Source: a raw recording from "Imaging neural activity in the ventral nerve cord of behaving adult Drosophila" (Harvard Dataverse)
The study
The authors open the dorsal thorax of adult flies, removing flight muscle and part of the gut, to image nerve cord neurons and neck connective axons by two-photon microscopy while the tethered fly can move its legs on an air-supported ball.

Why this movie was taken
It is one whole trial of many collected to assess the functional properties of DNa01, a pair of descending neurons whose axons run to the leg neuromeres. Left: x-z cross-section of the neck connective, 0.145 µm/px horizontally; vertical is depth, scale unknown, and optics elongate spots. Cyan is GCaMP6s (calcium), red is tdTomato (activity-independent), white is both. Spots are not individually identified and may include other axons; the fly's left and right are unrecorded. Right: simultaneous infrared side view, scale unknown; yellow is a computed tint marking pixels that moved during that frame; black means no video (it covers 0.7-235.5 s). 325 frames, 0.727 s apart, 0-235.5 s, each the mean of 2 scans, smoothed, not motion-corrected, so tissue shifts remain. Steps and walking direction are not resolved. No air puff was detected.

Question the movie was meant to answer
Does calcium in these axons change during the trial, and how, if at all, do changes relate to each other and to the fly's movement?

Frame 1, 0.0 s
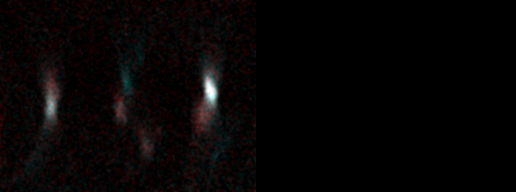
The neck connective is the cable through which the fly's brain commands its body. Here it is cut optically across, so each axon running through it appears as a spot stretched in depth. DNa01 is a pair of descending neurons, one per side, with cell bodies in the brain and axons that reach the leg neuromeres, where they can influence the circuits that move the legs. When spikes travel down such an axon, voltage-gated channels admit calcium; GCaMP6s binds it and brightens, then fades over a second or more, so spike bursts appear as smoothed rises. tdTomato ignores calcium, so a GCaMP6s rise without a matching tdTomato change points to activity, whereas a shared change suggests tissue movement.

At this moment two lateral axon profiles flank weaker medial ones, an arrangement compatible with a bilateral pair plus other labelled axons, though none is identified. One lateral profile has strong GCaMP6s and tdTomato beside a tdTomato-dominated neighbour; its counterpart is dimmer. Medially, one faint profile is mostly GCaMP6s and two are mostly tdTomato. This asymmetry could reflect calcium, expression or focus, and one frame cannot separate them. Behaviour is not yet recorded, so whether the fly is moving is unknown. The test is whether the two sides change together or separately, and with movement.

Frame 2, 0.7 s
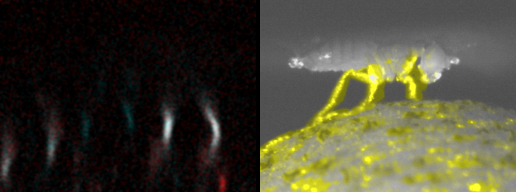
The fly is moving its legs on the ball as the video begins, and its neck connective is being displaced at the same time. The tint covers the visible legs and much of the ball's surface, so the ball is probably being turned by the legs, though neither gait nor direction can be read.

The axons now appear as two similar sets: each lateral profile and the GCaMP6s-dominated medial one has a partner at about the same sideways offset. Because two scans are averaged here, these are most likely the same axons caught in two positions, not newly active neurons. GCaMP6s and tdTomato shift together, and a tdTomato-only structure has come into view at the deep edge, both fitting tissue movement, perhaps from neck or body muscles pulling on the connective.

That averaging also dilutes each profile's brightness, so this frame shows no interpretable calcium change, and a response to movement remains untested.

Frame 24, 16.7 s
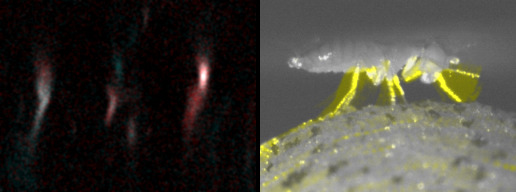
The two sides of the connective have changed calcium in opposite directions as the fly broke off ball turning to lift its forelegs. One lateral axon stayed GCaMP6s-rich through the preceding walking-like bout. Its contralateral counterpart began with balanced GCaMP6s and tdTomato, lost GCaMP6s from 1.5 to 3.6 s, and then stayed mostly tdTomato to 14.5 s.

As the ball slows at 15.3 s, the counterpart regains GCaMP6s in both of its displaced copies, chiefly toward the deep end, while the strong axon is still loaded. By 16.0 s the ball is still, the forelegs are extended ahead of the head, and the strong axon has begun to fade. By 16.7 s its GCaMP6s-to-tdTomato ratio is about half its walking value, though its tdTomato remains clear.

A rise and a fall on opposite sides are hard to explain by displacement alone, so spiking probably increased in one axon during slowing and dropped in the other with the stop. One such switch cannot show cause. The medial GCaMP6s-dominated profile changes little. The doubling at 15.3 s, and the return to a single set by 16.7 s, support the displacement reading at 0.7 s.

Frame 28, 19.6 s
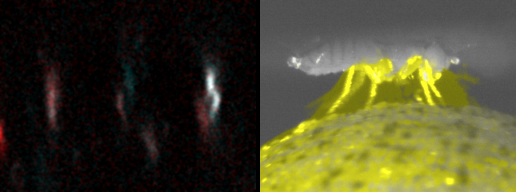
The two lateral axons have swapped back as the fly resumed turning the ball. The axon that carried strong GCaMP6s during the earlier ball movement has recovered it, while its contralateral counterpart has faded to mostly tdTomato. Vigorous leg and ball motion returns by 17.4 s, when the recovering axon is still tdTomato-dominated. Its GCaMP6s is clearly stronger at 18.2 s and remains high through 19.6 s, while the counterpart loses its GCaMP6s more gradually.

The profiles shift and double on the way, so absolute brightness is unreliable, but GCaMP6s changes relative to tdTomato in opposite directions on the two sides, which displacement alone would not readily produce. Spiking probably rose in one axon and fell in the other. A second, reversed switch strengthens the link between this imbalance and behaviour. The calcium lag does not mean the axon followed the movement, because GCaMP6s rises slowly. The faint medial GCaMP6s-dominated profile shows no comparable change, so the response is not shared by all labelled axons.

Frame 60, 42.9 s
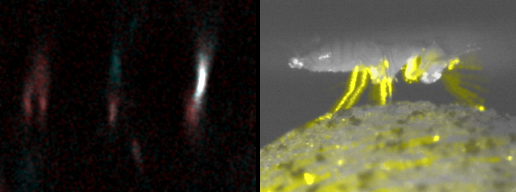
The quieter side of the connective fires in separate pulses while the fly goes on turning the ball, so calcium on this side does not simply report movement. The weaker lateral axon is GCaMP6s-rich by 21.1 s and holds this to about 25 s. It is mostly tdTomato at 27.6 s, then pulses again at 30.5-31.3 s and at 34.9-36.3 s, and has faded by 38.5 s. Its contralateral counterpart stays GCaMP6s-rich throughout, dipping only 10-15% in GCaMP6s-to-tdTomato ratio during the pulses. The two sides therefore overlap more than they trade, although the small dips run in the opposite direction, which displacement does not readily explain.

By 42.9 s the ball has slowed, with a foreleg sweeping ahead of the head, yet the strong axon is still loaded, unlike at 16.7 s. This slowdown has lasted less than about a second, too short for GCaMP6s to decay, so it does not test the link to ball movement proposed at 19.6 s. In paired recordings, the right-left difference in DNa01 firing is related to turning speed (PMC12279373); shifting steering drive is thus plausible, but untestable in this side view. The medial GCaMP6s-dominated profile shows no comparable pulses.

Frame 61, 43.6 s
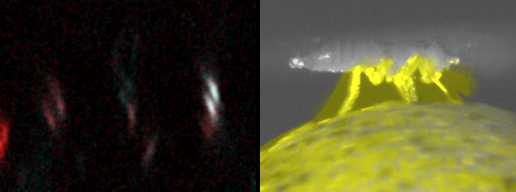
The fly has gone abruptly from sweeping a foreleg over a slowed ball to moving its visible legs together on a ball that now shifts almost everywhere, and the calcium imbalance between the two sides of its connective has not reversed. One lateral axon remains strongly GCaMP6s-positive, and its contralateral counterpart remains mostly tdTomato. The slowdown lasted only about one 0.7 s frame, so GCaMP6s would outlast even a complete pause in spiking. An unchanged imbalance therefore says little for or against a link to ball movement.

The connective itself is displaced: the profiles move sideways in the same direction and tilt, and a tdTomato-rich structure enters beside the outer axon. The strong axon's split into two parallel streaks is probably one axon caught in two positions, and its lower peak probably reflects that smearing, not falling calcium. Forces from the renewed leg or body effort plausibly pull on the connective.

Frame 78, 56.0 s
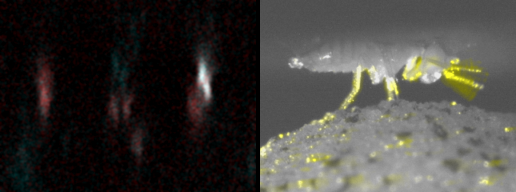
The two sides of the connective are not strictly reciprocal: during this bout of ball turning, the weaker lateral axon gains calcium while its counterpart stays high. Its GCaMP6s jumps relative to tdTomato at 46.5 s, slips, rises a little less at 49.4 s, and has faded by 50.9 s with the legs and ball still moving vigorously. The counterpart dips barely at all. Two short bursts on one side, added to sustained activity on the other, are the likeliest reading, so drive to the two sides can overlap.

By 56.0 s the ball has almost stopped and the forelegs are extended together and moving ahead of the head, probably rubbing. The weaker axon is mostly tdTomato, while its counterpart remains strongly GCaMP6s-positive, unlike at 16.7 s. The ball was still slowing at 55.2 s, so the pause is under a second old and this calcium is plausibly carried over from walking. The quieter side's lack of a rise is more telling: not every stop recruits it. The medial GCaMP6s-dominated profile changes little beyond displacement and smearing.

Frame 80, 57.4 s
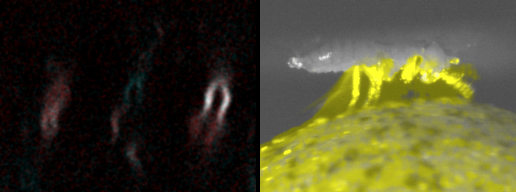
The fly breaks off its foreleg movement and goes back to driving the ball, and its left-right calcium imbalance carries through the switch with only a small dent. By 56.7 s the forelegs have come down toward the ball, the visible legs are sweeping and much of the ball is moving; this continues at 57.4 s. One lateral axon stays clearly GCaMP6s-positive, though its GCaMP6s-to-tdTomato ratio is about 15% lower at 56.7 s than at 56.0 s and only partly back at 57.4 s, as a brief gap in firing would look through a slow indicator. The dip is small enough that smearing could contribute. Its counterpart stays mostly tdTomato.

The connective is being shaken as movement resumes. The strong axon appears as a V, then an arch, and at 57.4 s the tdTomato-rich neighbour and medial GCaMP6s-dominated profile split sideways with it. This is most likely each axon caught on two paths, not branching or new activity. Because the paths meet at one depth and part at another, the tissue probably moves within a single scan, perhaps pulled by leg or body effort.

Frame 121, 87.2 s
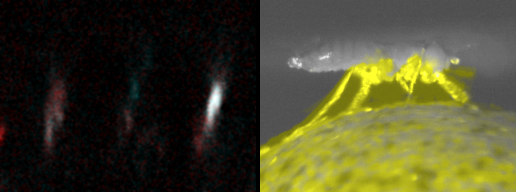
The two sides of the connective shift calcium in opposite directions and shift back during walking-like movement, while a real stop a few seconds earlier caused no swap. The ball halts briefly at 69.8 s, with a foreleg moving beside planted legs, and turns again by 70.5 s. The strong lateral axon dips only slightly, at 71.2-72.0 s, and recovers by 72.7 s, as a short gap in firing would leave it. The counterpart had already risen from its lowest level at 66 s and shows no clear response.

The swap itself comes in two pulses. The counterpart is GCaMP6s-rich at 77.0-78.5 s, weaker at 80.7 s, and rich again at 82.1-83.6 s, chiefly toward its deep end. The strong axon falls by about a fifth in the first pulse, recovers at 80.7 s and dips again at 82.1 s. By 87.2 s both have returned. Displacement does not readily explain such opposite changes, so spiking probably rose on one side as it fell on the other.

The ball slows for a single frame at 75.6 s, before the first pulse, but keeps moving through both. This fits a steering signal better than a walk-or-stop signal, though turning cannot be seen. The medial GCaMP6s-dominated profile shows no comparable swap.

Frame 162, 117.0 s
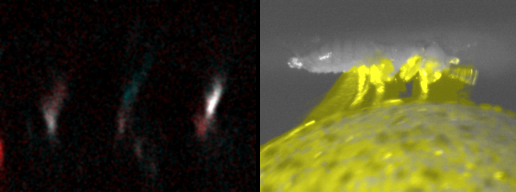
The fly keeps driving the ball in every view over these 30 s, and the strong side of its connective stays loaded while the quieter side pulses beneath it. One lateral axon remains strongly GCaMP6s-positive, apart from a shallow dip at 91.6 s as its counterpart rises. Continuous leg and ball movement can thus accompany a stable bias, perhaps a sustained turn, though direction is unknown.

The weaker side rises to near-balanced GCaMP6s and tdTomato at 97.4-98.1 s and is tdTomato-rich at 101.8-105.4 s. It peaks clearly at 109.8 s, when it is GCaMP6s-rich, falls to mostly tdTomato at 113-115 s, and is mixed at 117.0 s. The strong axon dips little at the 97-98 and 109.8 s peaks, so this added spiking mostly overlaps rather than trades, as at 45.8-49.4 s. At 117.0 s, GCaMP6s is concentrated at the weaker side's deep end and tdTomato at its shallow end. This "axon" may therefore be two adjoining profiles, the deeper one more active, so overlap could affect the size of the changes.

The medial GCaMP6s-dominated profile bends and splits with displacement but shows no clear calcium event.

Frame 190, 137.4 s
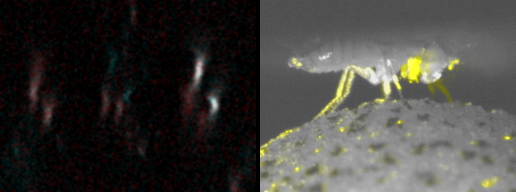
The two sides of the connective swap calcium and swap back again while the fly keeps driving the ball, repeating the reversible switch of 77-87 s. The weaker lateral axon gains GCaMP6s at 120.7 s and is GCaMP6s-rich at 123.6-127.2 s, when its counterpart has become relatively tdTomato-rich. By 130.8 s the counterpart has recovered GCaMP6s, and by 133.7 s the weaker side is mostly tdTomato. Its GCaMP6s gain is again strongest toward the deep end, so shifting overlap may contribute, but the opposite change across the midline favours transient, reciprocal spiking. A brief change in turning drive would fit, though turning cannot be seen.

By 137.4 s the ball has almost stopped and movement is concentrated in the forelegs. The swap had already reversed, so it did not signal this stop, and the restored imbalance persists, though slow indicator decay could prolong it. All profiles are doubled despite the nearly still ball, so foreleg or body effort without walking can probably displace the connective.

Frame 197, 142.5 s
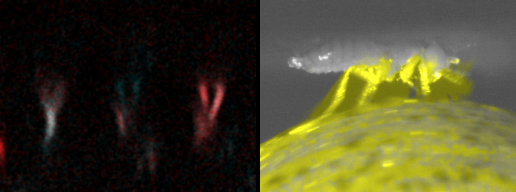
The fly stands still with its legs planted, and the calcium imbalance in its connective drains away, leaving both lateral axons mostly tdTomato. After the forelegs come down at 138.1 s, the strong axon is still fairly GCaMP6s-rich at 138.8 s, weaker by 139.6 s and tdTomato-dominated by 141.0 s, its GCaMP6s-to-tdTomato ratio having halved in about 2 s. Its tdTomato persists and the profiles are compact and undisplaced, so spiking probably dropped and the indicator decayed. Recorded DNa01 neurons hyperpolarize when a walking fly briefly stops (PMC12279373), which fits. Such slow decay also explains why shorter slowdowns barely dented this axon.

Legs and ball restart by 141.7 s. At 142.5 s the opposite axon is GCaMP6s-rich at its deep end, while the formerly strong one, doubled by displacement, remains tdTomato-dominated. Drive has probably resumed on the other side; whether it led the restart cannot be resolved. Movement may set whether the strong axon is active, and steering which side. The medial GCaMP6s-dominated profile persists through the standstill, unlike the strong lateral axon.

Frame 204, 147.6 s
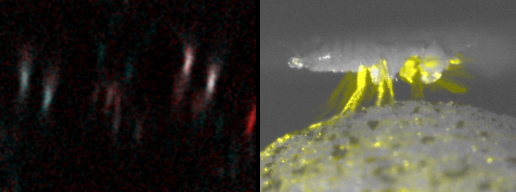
The renewed bout of ball turning brings calcium back to the axon that had lost it during the standstill, after the opposite side had already risen. The formerly strong axon is tdTomato-dominated at 142.5 s, gains GCaMP6s through 143.2-143.9 s and is GCaMP6s-rich by 145.4-146.1 s, while its counterpart has become relatively tdTomato-rich by 145.4 s. Spiking probably resumed on both sides in sequence, with partial overlap. This supports movement-related drive whose side can shift, though not a fixed order at restart.

The counterpart rises again at 146.1-146.8 s, while the ball is still turning but slowing, and is GCaMP6s-rich by 147.6 s, when the ball is near still and a foreleg reaches ahead of the head. The strong axon is by then slipping back toward tdTomato. Because GCaMP6s rises slowly, the counterpart's firing probably began before the stop, during slowing, as at 15.3 s; foreleg reaching over a still ball did not start it. It may therefore be active around slowing or turning, not only during steady walking.

The connective is now strongly displaced, doubling every profile, but both copies on each side share the same GCaMP6s-to-tdTomato balance.

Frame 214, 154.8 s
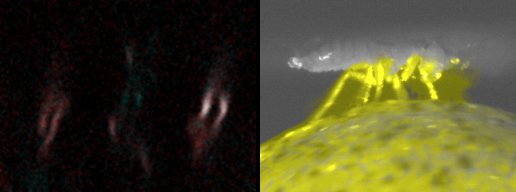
The fly pauses and restarts, and calcium falls on both sides of its connective before returning on only one. At 149.0 s the ball is still and a foreleg moves ahead of the head; the formerly strong axon is tdTomato-dominated, and its counterpart is losing the GCaMP6s it held at 147.6 s. Foreleg movement alone therefore does not sustain calcium in either axon, weakening the foreleg link I suggested at 147.6 s.

Legs and ball are moving again at 149.7 s with the strong axon still tdTomato-dominated, but by 151.2 s it is GCaMP6s-rich while its counterpart has faded to mostly tdTomato. Spiking probably resumed on one side around the restart, with the indicator's slow rise hiding the exact order. The counterpart does not rise first, unlike at 142.5 s, so restarts have no fixed side sequence.

The ball nearly stops again at 153.4 s with GCaMP6s still high, plausibly carry-over. By 154.8 s vigorous movement is back, yet the strong axon's GCaMP6s is somewhat weaker relative to tdTomato, as a briefly interrupted drive might leave it.

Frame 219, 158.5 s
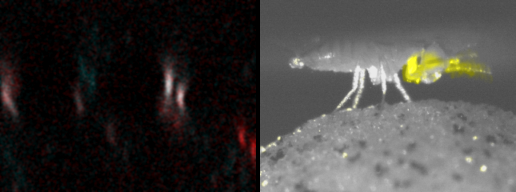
The resumed walking-like bout refills the formerly strong axon with calcium, which starts to drain as the fly stops the ball and turns to foreleg movement. GCaMP6s in this axon strengthens relative to tdTomato by 155.5 s and stays high through 157.0 s, so the weakening at 154.8 s was brief and drive probably recovered. The ball is still moving at 157.0 s, slows sharply by 157.7 s and is still at 158.5 s, with the forelegs reaching ahead of the head and the other legs planted. By 158.5 s the axon has become relatively tdTomato-rich, as falling spiking and indicator decay would produce.

The counterpart stays tdTomato-dominated until 157.0 s, then gains a little GCaMP6s at 157.7 s as the ball slows. This resembles 16.7 and 147.6 s, but is small and partly obscured by displacement.

The whole connective shifts sideways by about 6 µm, bringing a tdTomato-only structure into view, and stays shifted with the ball still. It did not shift while the fly stood with its forelegs planted at 138.8-141.0 s, so foreleg or neck posture, not just stopping, probably pulls on it.

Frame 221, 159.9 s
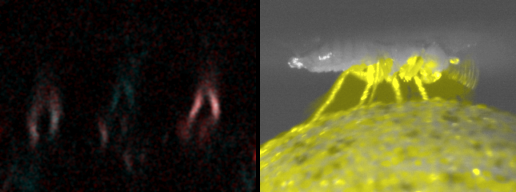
The fly lowers its forelegs and resumes driving the ball, while calcium continues to drain from the formerly strong axon and begins to rise on the other side. The strong axon is already more tdTomato-dominated at 159.2 s, when a foreleg is coming down and the ball barely moves. It is more so at 159.9 s, with legs and ball moving vigorously, so its spiking has probably stayed low since the pause, or resumed too recently for GCaMP6s to show.

The counterpart is still mostly tdTomato at 159.2 s, then gains GCaMP6s toward its deep end at 159.9 s. Both of its displaced copies show this, favouring modest new spiking over smearing, although overlap with an adjoining profile remains possible. This resembles the restart at 142.5 s, not that at 151.2 s, so either side can rise first.

The connective swings back as the forelegs come down, before full ball movement, supporting a postural pull. The arches at 159.9 s are probably single axons caught on two paths.

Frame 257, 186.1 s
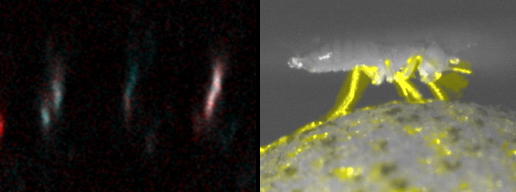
Both sides of the connective are loaded with calcium for much of this bout of ball turning, before the balance reverses as the fly slows. The strong axon, tdTomato-dominated at 159.9 s, is GCaMP6s-rich by 162.8-164.3 s and stays high, with shallow dips, to 183.9 s, so its spiking probably resumed after the restart. The counterpart is far from idle: it pulses repeatedly, at 162.8, 165.7 and 170.1-170.8 s, and most strongly at 173.7-176.6 s, its deep end GCaMP6s-rich while the strong axon loses little. This is the longest overlap so far. It is mostly tdTomato by 181.0-181.7 s.

The reversal begins during slowing, before the near-stop. By 185.3 s the counterpart is GCaMP6s-rich and the strong axon is starting to fall, with the ball slowed but moving. By 186.1 s the ball has nearly stopped, a foreleg reaches ahead of the head, and both of the counterpart's displaced copies are GCaMP6s-rich, favouring new spiking over smearing. The strong axon's decline could be reduced drive plus indicator decay.

This resembles 16.7 and 147.6 s, so the counterpart may fire around some slowings, though not at 56.0 or 137.4 s. The medial GCaMP6s-dominated profile shows no matching reversal.

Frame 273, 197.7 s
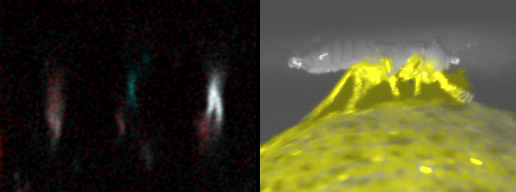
The two sides of the connective trade calcium twice more and then return to the familiar imbalance as the fly moves from halting starts into vigorous ball turning. The counterpart peaks at 186.8-187.5 s, its highest GCaMP6s-to-tdTomato ratio so far, while the strong axon is at a trough. With legs and ball moving again from 187.5 s, the strong axon climbs through 188.3 s to GCaMP6s-rich at 189.7 s. The ball slows again at 189.7-190.4 s, and the strong axon falls to a second trough at 191.9 s. Renewed turning then brings it back from 192.6 s to strongly GCaMP6s-positive by 197.7 s. Its counterpart roughly mirrors this, low at 189.7-190.4 s, GCaMP6s-rich at 191.9 s and mostly tdTomato by 197.7 s.

The strong axon's calcium thus tracks each start and stop with a delay of about 1-2 s, as spiking tied to walking bouts would look through slow GCaMP6s. The rise at 189.7 s builds smoothly over several frames, so it is unlikely to be a display artefact. The counterpart holds calcium through renewed movement, and the two sides overlap at 194.8-196.2 s, so the slowing-related firing suggested at 186.1 s is too narrow; it may accompany hesitant or turning phases, though turning is not visible. The medial GCaMP6s-dominated profile again shows no matching alternation.

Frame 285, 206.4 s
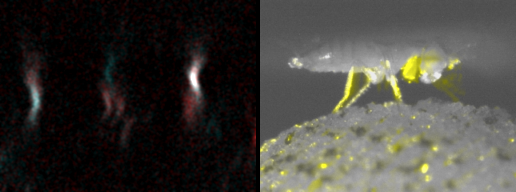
The fly drives the ball steadily and then abruptly stops to move its forelegs at its head, and the quieter side of its connective gains calcium as it slows. From 197.7 to 205.0 s the legs and ball move vigorously; the strong axon stays GCaMP6s-rich and its counterpart mostly tdTomato, apart from a brief pulse at 203.5 s, as a sustained one-sided drive would produce. At 205.7 s the ball is slowing and the counterpart's deep end is already gaining GCaMP6s. By 206.4 s the ball is nearly still, the rear legs are on it and the forelegs are raised near the head, perhaps grooming. The counterpart's deep end is now GCaMP6s-rich, while the strong axon remains bright but more tdTomato-weighted, as early indicator decay would look.

Added spiking is likely, and because GCaMP6s rises slowly it probably began before the full stop; a brief turn during stopping could explain it. This resembles 16.7, 147.6 and 186.1 s, so such transitions often, though not always, recruit this side.

The whole connective shifts sideways by nearly 3 µm as the forelegs rise, supporting the postural pull proposed at 158.5 s. The medial GCaMP6s-dominated profile moves with it without comparable change.

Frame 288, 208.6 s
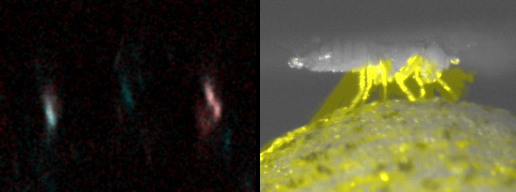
The fly lowers its forelegs and resumes driving the ball, but the strong axon keeps losing calcium while its counterpart stays loaded, completing the reversal that began at 206.4 s. By 207.2 s the legs are sweeping and the ball is moving, and both continue through 208.6 s. The strong axon's GCaMP6s weakens relative to tdTomato from 207.2 s and is clearly the lesser signal by 207.9-208.6 s. Both of its displaced copies share this balance at 207.9 s, so smearing alone is unlikely, although saturation at 206.4 s may exaggerate the drop. Its spiking has probably fallen since the pause, leaving the indicator to decay.

The counterpart's deep end remains GCaMP6s-rich over the same 2 s, suggesting continued firing rather than carry-over. My 206.4 s emphasis on stopping was therefore too narrow: this side's activity spans the restart, as at 142.5 and 159.9 s, and a turn through the transition would fit.

The connective swings back as walking resumes. The medial tdTomato-rich profiles fade, probably by leaving the imaged plane, while the GCaMP6s-dominated one persists.

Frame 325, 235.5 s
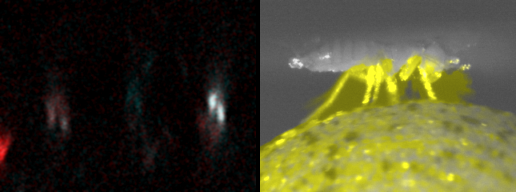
The strong axon loses still more calcium, recovers, and ends the trial loaded while the fly drives the ball, though not without another swap. It reaches a trough at 210.1 s, with the ball briefly slower at 209.3 s, and is GCaMP6s-rich by 213.0 s. Its counterpart stays GCaMP6s-rich to 220 s, so both sides are loaded together at 213-217 s. At 219.5 s the balance reverses once more: the strong axon is tdTomato-weighted in both displaced copies while the counterpart is GCaMP6s-rich, again without a stop, though the ball slows a little at 218.8 s. By 222.4 s this has undone itself. The counterpart then pulses at 226.1-229.0 s and fades by 231.1-235.5 s as the strong axon stays bright: mostly added firing on one side rather than a trade.

Across the trial, the strong axon's calcium follows ball movement by about 1.5 s and falls after each pause. Its counterpart follows neither stops nor starts but tends to move opposite to it, and it is on average more GCaMP6s-rich late than early. Movement-related drive with a changing left-right bias, perhaps steering, fits best, but turning and cell identity remain untested. The medial GCaMP6s-dominated profile bends and dims with displacement, without matching alternation.

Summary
DNa01 descending axons carry brain commands through the neck to leg circuits. Spiking admits calcium, which GCaMP6s reports slowly; tdTomato helps separate activity from displacement. Two lateral profiles, plausibly but not provably the DNa01 pair, behaved differently. The strong axon was usually GCaMP6s-rich during ball turning, and its GCaMP6s-to-tdTomato ratio fell after every one of ten pauses, on average to about two-thirds about 1.5 s after onset. Very short pauses (56.0, 69.8 s) left only a dent, while the 138-141 s standstill emptied it. Its counterpart rose in pulses: reciprocally without a stop (77-84, 121-128, 219.5 s), in overlap (46.5-49.4, 173-177, 213-217 s), and around several slowings or restarts (15-17, 142.5, 147.6, 186, 206-208 s), often starting before the ball was still. The likeliest system is movement-related drive with a shifting left-right bias, which could steer the legs. The connective moved throughout, doubling and bending profiles.

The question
Yes for calcium and, for one axon, yes for movement. GCaMP6s shifts relative to tdTomato in opposite directions on the two sides (r about -0.4 overall, -0.7 away from pauses), which displacement does not readily explain; yet they are not strictly reciprocal, since they can overlap. The strong axon's ratio follows ball movement by about 1.5 s (r about 0.6, far above time-shifted controls). That delay accounts for its high calcium at 56.0 and 137.4 s and its low calcium at 159.9 s, but not for its dips during uninterrupted walking. The counterpart shows no overall relation to ball movement. In recordings from other flies, DNa01 hyperpolarizes at stops and its right-left difference is related to turning speed (PMC12279373), which fits both features. Turning, steps, causal order and cell identity cannot be read here.

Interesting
First, the strong side dominates early, but the counterpart's typical ratio rises by about half from the first to the last third of the trial, mainly through more GCaMP6s, with little loss of tdTomato. This could reflect a changing turning bias or state. The trend is fairly certain; its cause is not. Ball-rotation tracking and repeats across flies would test it; unilateral silencing could test its effect on turning.

Second, the medial GCaMP6s-dominated profile shows no matching alternation and does not fall in the standstill. It may be another neuron with different drive, or have high resting GCaMP6s and little tdTomato. I am moderately sure of the difference, though its signal is faint. Single-cell labelling and tracing, with calcium-insensitive GFP controls, could identify it.

Third, the connective shifts the same way, by about 1.5-6 µm, when the forelegs are raised (16.0, 56.0, 137.4, 148.3, 153.4, 158.5, 206.4 s), and swings back when they are lowered. It does not shift in the planted standstill, suggesting that posture or neck muscles pull on it. I am fairly sure of the association, less of the cause. Tracking tdTomato alongside leg and neck angles, then restraining the forelegs, would test this.

